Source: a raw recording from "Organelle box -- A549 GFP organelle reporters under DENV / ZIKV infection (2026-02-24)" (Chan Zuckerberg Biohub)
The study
Live A549 human lung adenocarcinoma cells, each well carrying one GFP-tagged organelle marker, were imaged in 3D every 6 h on a spinning-disk confocal, either uninfected (two replicate wells) or infected with dengue or Zika virus. The collection allows organelles and cell shape to be compared across these conditions.

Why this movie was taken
It is one of nine Zika fields (well D3) with this marker, and was not chosen for what it shows. Both grey panels show the same field. Left: GFP-tagged VPS35, a marker for retromer / endosomes, as a maximum projection that may not span the cells' whole depth; gamma 0.7, fixed contrast, and the brightest parts can saturate. Right: label-free phase, one plane. There are only 4 frames, at 0, 6, 12 and 18 h after the first; filming began a few hours after virus was added, and the dose is not given. Scale 0.352 µm per pixel. No channel reports which cells are infected. Cells can move, divide or detach unseen between frames. Bleaching, drift and focus are not corrected. Fields of one well may overlap and are not independent replicates.

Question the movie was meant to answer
Do the VPS35 signal and the cells' number, shape or arrangement change over 18 h in a Zika-treated well, and how does this compare with uninfected and dengue wells?

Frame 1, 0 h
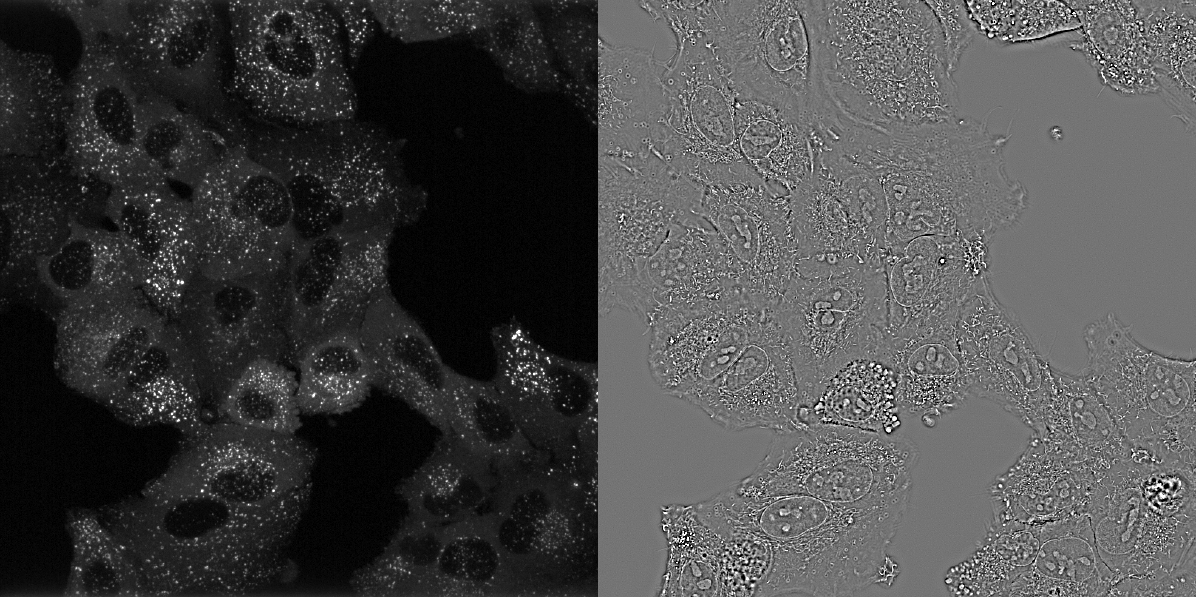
Retromer is at work in these A549 cells, an epithelial-like lung line. VPS35 is the scaffold of its cargo-binding core, with VPS26 and VPS29. In work on other cells, Rab7 and SNX3 recruit this core to endosomes (PMC6031384), where it diverts receptors from lysosomal breakdown toward the Golgi or plasma membrane. Both pools show here: VPS35 marks many discrete puncta, presumably endosomes, above a dim cytosolic haze that is weaker in the nuclei. Puncta over nuclei probably lie above or below them, stacked by the projection.

Zika is known to enter by endocytosis, fuse from acidified endosomes and replicate on ER membranes, so the series asks whether infection later disturbs endosomes or cell survival. Virus was added hours ago, so this is not a pre-infection baseline, and nothing identifies infected cells.

Most cells are flat and spread, joined into one connected but broken layer around open gaps, which take up about 28% of the field; one extends a thin, VPS35-poor lamella into a gap. Retromer varies between neighbours: some scatter fine puncta, others gather large, bright ones beside the nucleus or toward one end. Differing tag expression or endosomal state could explain this. Most nuclei are oval, but two near the lower right already curve around a cluster of puncta. A few compact, coarsely granular cells sit at the gap margins, and one carries a cluster of rounded protrusions on its free edge. They may be blebbing under stress, freshly settled or simply thicker, and cannot yet be attributed to Zika.

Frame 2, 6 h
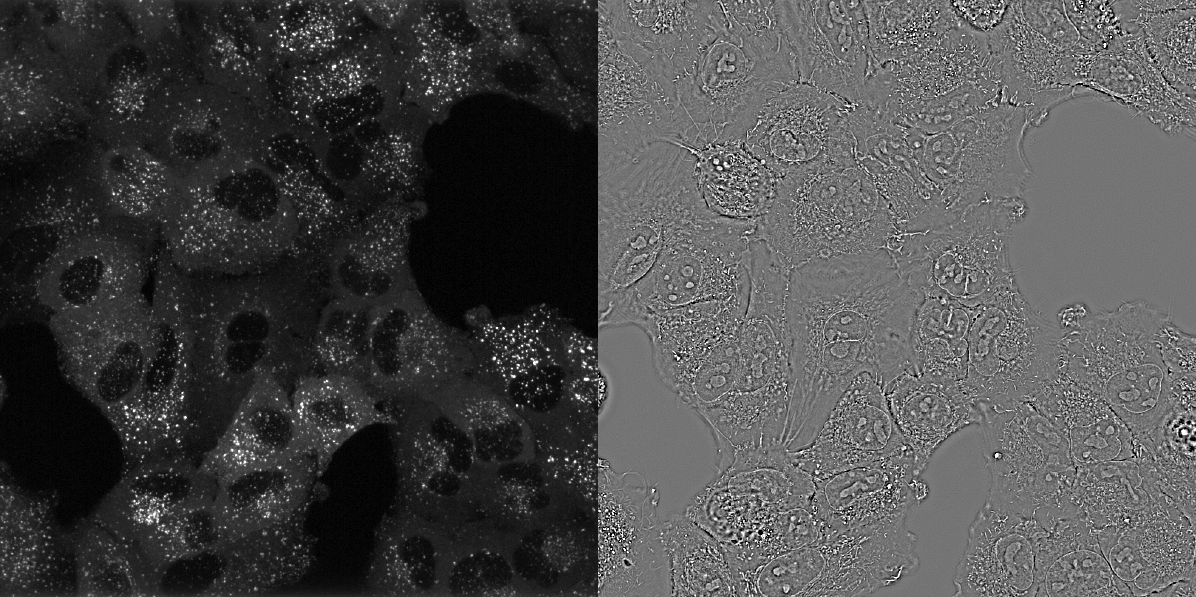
The cells are still spreading and moving as a coherent sheet, with no sign so far of widespread death. Over 6 h they advance from several sides into open substrate, cutting it from about 28% to 16% of the field. The largest gap shrinks from roughly 7,200 to 4,400 µm², and the strip of cells between it and the small gap below widens from about 20 to 43 µm at its narrowest. More cells now seem to fill the field, but migration, division and entry from outside cannot be told apart at this interval. Smooth, inward-curving margins suggest actomyosin tension along the free edges.

Retromer remains on discrete puncta, often gathered on one side of the nucleus, so its endosomal recruitment persists. Several nuclei, mostly toward the lower right, curve around such clusters. The sparsely labelled central cell, with two closely apposed nuclei, still has few puncta, so neighbours continue to differ.

Two compact marginal cells, probably recognisable by their brighter cytosolic VPS35, have flattened and become angular. The coarsely granular one has lost its rounded protrusions and now shows a clear nucleus, so it was probably still spreading or blebbing reversibly; this weakens my earlier suggestion of stress. Other granular cells are present, but nothing ties them to Zika.

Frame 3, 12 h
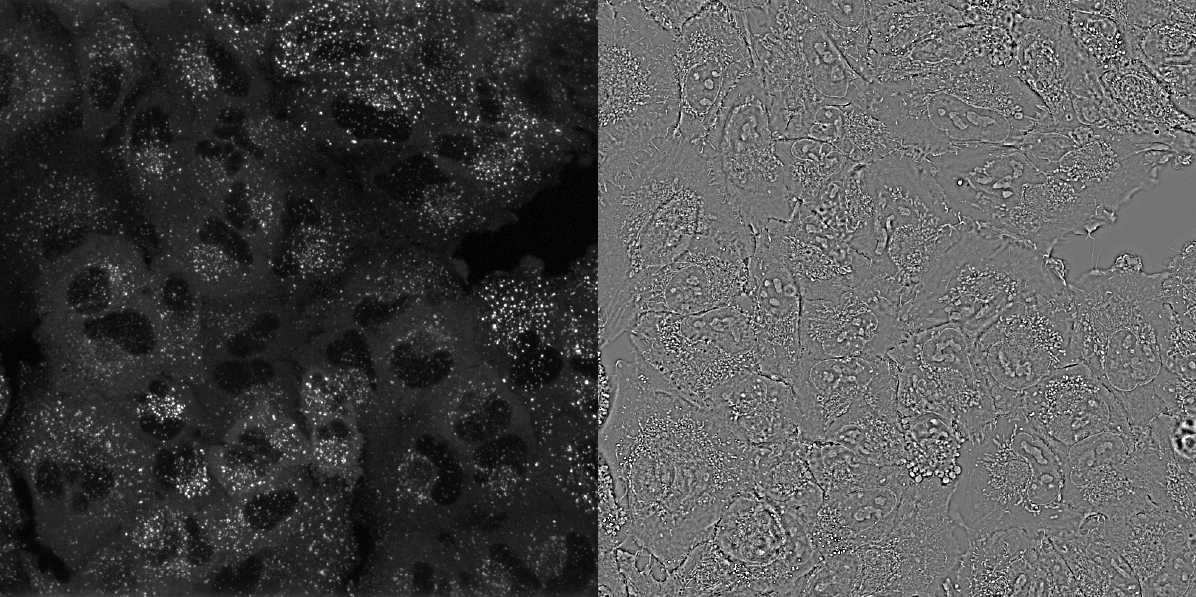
The cells have nearly completed a continuous layer, leaving about 3% of the field open. Over 6 h they cover the two lower gaps, apart from thin seams, and reduce the large one to a wedge of about 1,100 µm², with cells above it advancing farther than the bright, coarse-puncta cell below. The remaining edge is now irregular, with broad, VPS35-poor protrusions. Lamellipodial crawling and spreading are therefore likely; the smooth, inward-curving margins I stressed at 6 h have largely gone, so tension along them cannot be the whole explanation. Division may also contribute.

Retromer remains largely punctate, with about as many puncta per cell area as at 0 and 6 h and no obvious shift of VPS35 into the cytosol. The coarse-puncta cell keeps its bright endosomes, which favours a lasting difference between cells over a brief response. Near the lower right, one strongly curved nucleus partly encloses a round, VPS35-poor area ringed by puncta. A Golgi–centrosome region could exclude endosomes like this; so could the compacted ER of a Zika replication site, beside which nuclei become bean-shaped in astrocytoma cells (PMC8699624).

One of the two compact cells beside the former lower gap now has a cluster of rounded protrusions. Its granular neighbour carried similar ones at 0 h and lost them while flattening, so reversible blebbing or edge activity is plausible, early death is not excluded, and neither can be tied to Zika. Neighbours stay spread, so widespread killing is still not evident.

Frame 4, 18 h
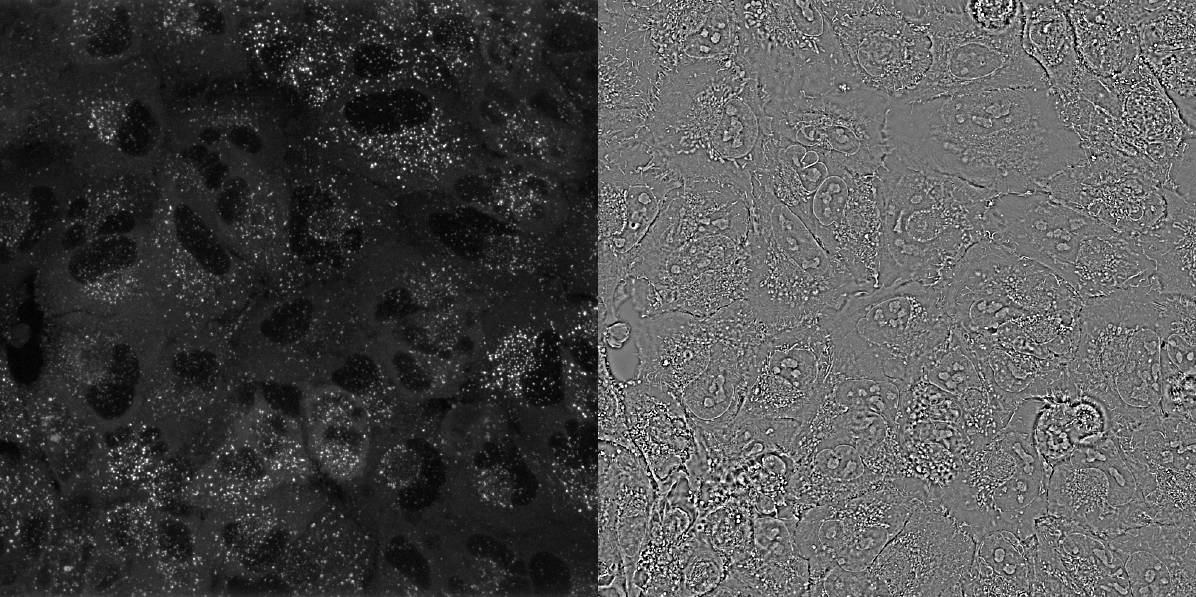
The cells have closed the large gap, completing an almost continuous layer; only a narrow opening of about 200 µm² remains at the far-left edge. Cells at the lower left are crowded and appear to overlap, so migration, and possibly division, now probably causes packing rather than advance.

Retromer stays on discrete endosomes. The coarse-puncta cell still outshines most neighbours, but its puncta are typically about 30% dimmer than at 0 h and look finer, while puncta across the field barely change. Its difference therefore lasts but may be fading, though focus and thickness could contribute. Its cluster, which faced the free edge, now lies beside the nucleus; loss of front–rear polarity after closure could explain this, as could cell turning. Several nuclei still curve around central puncta, and the ringed, VPS35-poor area at the lower right persists. Zika replication sites distort nuclei into a bean shape in other work (PMC8699624), but an ordinary centrosome–Golgi region can also sit there, and uninfected wells contain similar curved nuclei.

The compact cell with rounded protrusions persists without obvious ones, but stays compact and coarsely granular, so it has survived without clearly respreading. One newly rounded, paired-looking body lies over the right half of the sheet and may be dividing or dying; its VPS35 is faint and blurred, so it may lie largely above the imaged depth. Another rounded cell at the upper edge sits where one was already rounded at 6 h. This field shows no widespread death or retromer loss, but that does not exclude infection: in other work, wild-type A549 cells kept their confluence for 6 days after low-dose Zika (PMC7349056).

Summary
Retromer recycles receptors from endosomes to the Golgi or plasma membrane; VPS35 scaffolds its core on endosomes and also forms a cytosolic pool. Both pools are visible throughout, as bright puncta above a dim haze.

At 0 h the A549 cells form one connected layer broken by open gaps. By 6 h they have advanced from several sides, with smooth, inward-curving edges. By 12 h the lower gaps are thin seams, and broad, VPS35-poor protrusions cross the largest gap, so lamellipodial crawling is probably a main driver. By 18 h the layer is almost continuous and locally crowded. Open substrate falls from about 28% to 16%, 3% and under 1%. More nuclei fill the field (roughly 27, then about 40, by eye), but division and immigration cannot be separated.

Retromer does not collapse into the cytosol. Puncta often cluster beside nuclei, and neighbours keep different punctum brightness. Some nuclei curve around these clusters from the start, and some do so strongly at 12 and 18 h. Compact cells lose rounded protrusions, one while flattening, the other while staying compact. One newly rounded body appears at 18 h.

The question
The movie answers this partly. Arrangement changes clearly: a gapped layer becomes nearly closed, cell number in the field appears to rise, and shapes become less free-edged and more tightly packed. VPS35 stays punctate: detected puncta number about 42, 43, 43 and 38 per 1,000 µm² of cell area, and the haze varies by about 15%. Small changes are unproven, because thickness and focus also change. Widespread death is not visible, but detached cells could be missed.

Other fields argue against a Zika-specific reading of these changes. From 0 to 18 h, open substrate falls from 24 to 3% in a second Zika field, from 30–41% to 0–11% in three uninfected fields, and from 47 to 11% in a dengue field. Puncta density goes from 48 to 40, from 37–43 to 29–46, and from 40 to 30. These overlapping ranges come from few fields in single wells, with different starting densities, so they exclude only a large field-wide effect. Without infected-cell identity, no change can be assigned to Zika; wild-type A549 cells kept their confluence for 6 days after low-dose Zika in other work (PMC7349056), so survival does not show they are uninfected.

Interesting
1. Indented nuclei: a few nuclei already curve around VPS35 clusters at 0 and 6 h, and strongly bean-shaped ones are present at 12 and 18 h. One partly encloses a round, VPS35-poor area, roughly 10–13 µm across, ringed by puncta. In astrocytoma cells, Zika gathers the ER into a large, often ring-shaped compartment beside a bean-shaped nucleus, rare at 12 h after infection and common at 24 h (PMC8699624). The timing could fit, but uninfected wells here also contain curved nuclei, so crowding or an ordinary centrosome–Golgi region remains possible. I am sure such nuclei exist, unsure of any increase or cause. Stain NS3 or dsRNA, ER, Golgi and centrosome, and score blind against density-matched uninfected wells.

2. Persistent coarse endosomes: one right-hand cell stays brighter than most neighbours for 18 h, although its typical punctum dims by about 30%. This suggests a lasting but possibly fading difference in tag expression or endosomal state; cause unknown. Compare endogenous VPS35, Rab5, Rab7 and LAMP1, and receptor recycling.

3. Endosome repositioning: that cell's cluster faces the free edge at 12 h but lies beside the nucleus at 18 h, after closure. Lost front–rear polarity is possible, with low confidence from one cell. Film every few minutes with a centrosome marker, with and without reopening the gap.

